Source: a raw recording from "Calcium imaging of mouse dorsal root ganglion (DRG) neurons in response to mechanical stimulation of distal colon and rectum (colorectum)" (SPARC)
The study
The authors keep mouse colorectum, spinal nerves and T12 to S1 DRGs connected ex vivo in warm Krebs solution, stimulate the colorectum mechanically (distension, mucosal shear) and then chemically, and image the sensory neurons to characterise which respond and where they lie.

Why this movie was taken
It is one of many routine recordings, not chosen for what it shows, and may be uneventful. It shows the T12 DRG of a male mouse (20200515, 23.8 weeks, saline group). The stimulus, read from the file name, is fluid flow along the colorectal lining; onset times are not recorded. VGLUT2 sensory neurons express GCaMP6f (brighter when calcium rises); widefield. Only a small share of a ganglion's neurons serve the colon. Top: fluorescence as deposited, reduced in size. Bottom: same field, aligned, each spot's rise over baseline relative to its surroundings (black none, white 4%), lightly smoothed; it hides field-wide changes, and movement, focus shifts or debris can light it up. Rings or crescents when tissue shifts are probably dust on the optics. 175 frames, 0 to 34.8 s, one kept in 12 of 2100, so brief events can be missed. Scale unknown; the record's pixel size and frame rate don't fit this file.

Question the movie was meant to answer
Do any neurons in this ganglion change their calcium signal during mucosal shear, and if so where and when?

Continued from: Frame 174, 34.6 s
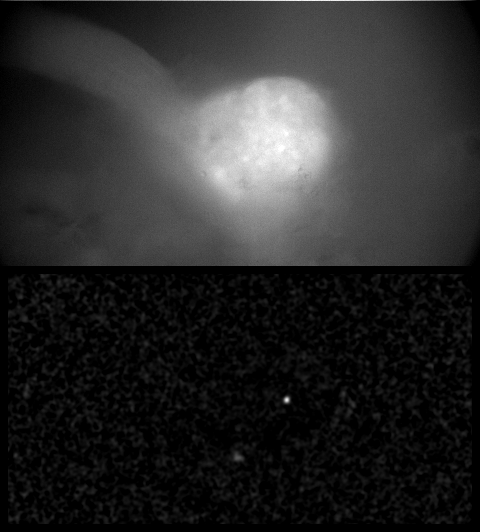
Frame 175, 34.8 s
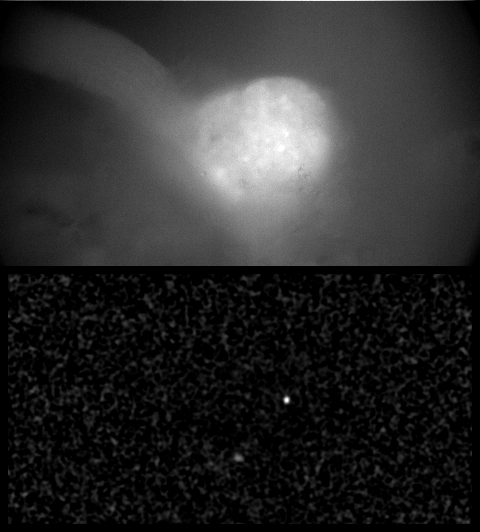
The recording ends with the fourth neuron still holding its calcium high and the sixth, at the edge, only partly cleared. Over these last 0.2 s the fourth soma stays compact, in place and at least as bright, so spikes have probably continued to arrive recently, and its burst is cut off before any decay can be seen. The edge neuron's signal, about half its peak, does not fade further, so a few late spikes or slow clearance could be sustaining it. The coarser grain across the whole field, tissue and surroundings alike, is noise and not new firing.

Across the movie, then, six somata in this T12 ganglion change their calcium, in staggered bursts lasting from about one second to more than ten, while the rest show no clear local rise. Activity was already present in the first frame, it went on after the strong tissue movement of about 5.8 to 28 s had ended, and no common onset appears. Sparse colonic drive and spontaneous firing both remain possible; shear is unproven as the cause.

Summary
Sensory neurons in this T12 ganglion send one axon branch to peripheral tissue and another to the spinal cord. When spikes invade a soma, calcium enters and GCaMP6f brightens, then dims as pumps and exchangers clear the load. Most neurons showed no local rise, while six fired in staggered episodes, each raising its fluorescence by about 2 to 5%.

The first, in the middle, fired from the start to about 4.6 s as separate jumps, and again from 25.2 to about 27.2 s. The second, toward the smooth outer border, was faintly raised from 4.6 s and clearly active from 7.4 to about 14.4 s. The third, nearer the trunk, was raised from about 9.6 to 21 s and weakly near 27 to 29 s. The fourth, on the side away from the trunk, fired at 14.6 to 18.8, 22 to 23 and 28.4 to 31.6 s, and was rising at the end. The fifth, near the outer border, fired at 18.6 to 21 s. The sixth, at the edge beside the dim tissue below, was active from 29.8 s. A broad central patch after about 21 s does not behave like a soma.

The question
Partly answered. Yes: six soma-sized sites change their calcium, at the places and times above. The signals are compact, keep their places and do not follow the back-and-forth of the tissue, so neuronal calcium is the best reading.

Whether shear caused them is not shown, but the tissue offers a clue to timing. The nerve trunk swings strongly, and the haze around the ganglion flickers, only from about 5.8 to 28 s. A shear recording of another animal's L1 ganglion has a similar bracket, about 7 to 27 s, whereas the distension recording of this ganglion shows only isolated jerks. Flow or its pump is the likely cause, though this is inferred. If so, one cell fired before flow, six clear bursts began during its 22 s and three in the 7 s after it. The second cell's clear rise, 1.5 s after onset, is the best candidate response, but its faint rise came first. The display could also hide a ganglion-wide response, and frame sampling could miss brief ones.

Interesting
1. Firing was no denser during the probable flow than after it, and the distension recording of this same ganglion shows equally staggered, long bursts, one of them in exactly the first neuron's soma. Much of this activity may therefore be ongoing and not shear-specific. In mice, few neurons in T10 to T12 ganglia were traced from the distal colon (PMC11263295), so some cells may serve other organs. Confidence is moderate. Recording with flow off and on at logged times, with colon neurons retrogradely labelled and the nerve then blocked, would separate these.

2. Calcium dynamics differ between cells. The first neuron's opening episode is a sawtooth of separate jumps, whereas the second and third stay raised for 7 to 11 s, well beyond GCaMP6f's usual decay. In a related preparation single spikes were resolved up to about 4 Hz, while faster firing gave a raised level (PMC6513768), so the contrast may reflect low against higher firing rates; slow clearance or release from stores is possible. Confidence is moderate, since the time scale is uncertain. Full-rate frames, electrical recording and store depletion could test this.

3. Activity passed among separate cells without a common onset, unlike the clustered firing of adjacent neurons in nerve-injured ganglia, which blood-vessel movement can trigger through Piezo2 (PMC12140901). Here the trunk tugged on the ganglion for 22 s without recruiting a cluster. Independent endings active at different moments would fit, as would chance. Confidence is low with so few events. Longer recordings tested against shuffled timing, with colonic movement filmed, would help.

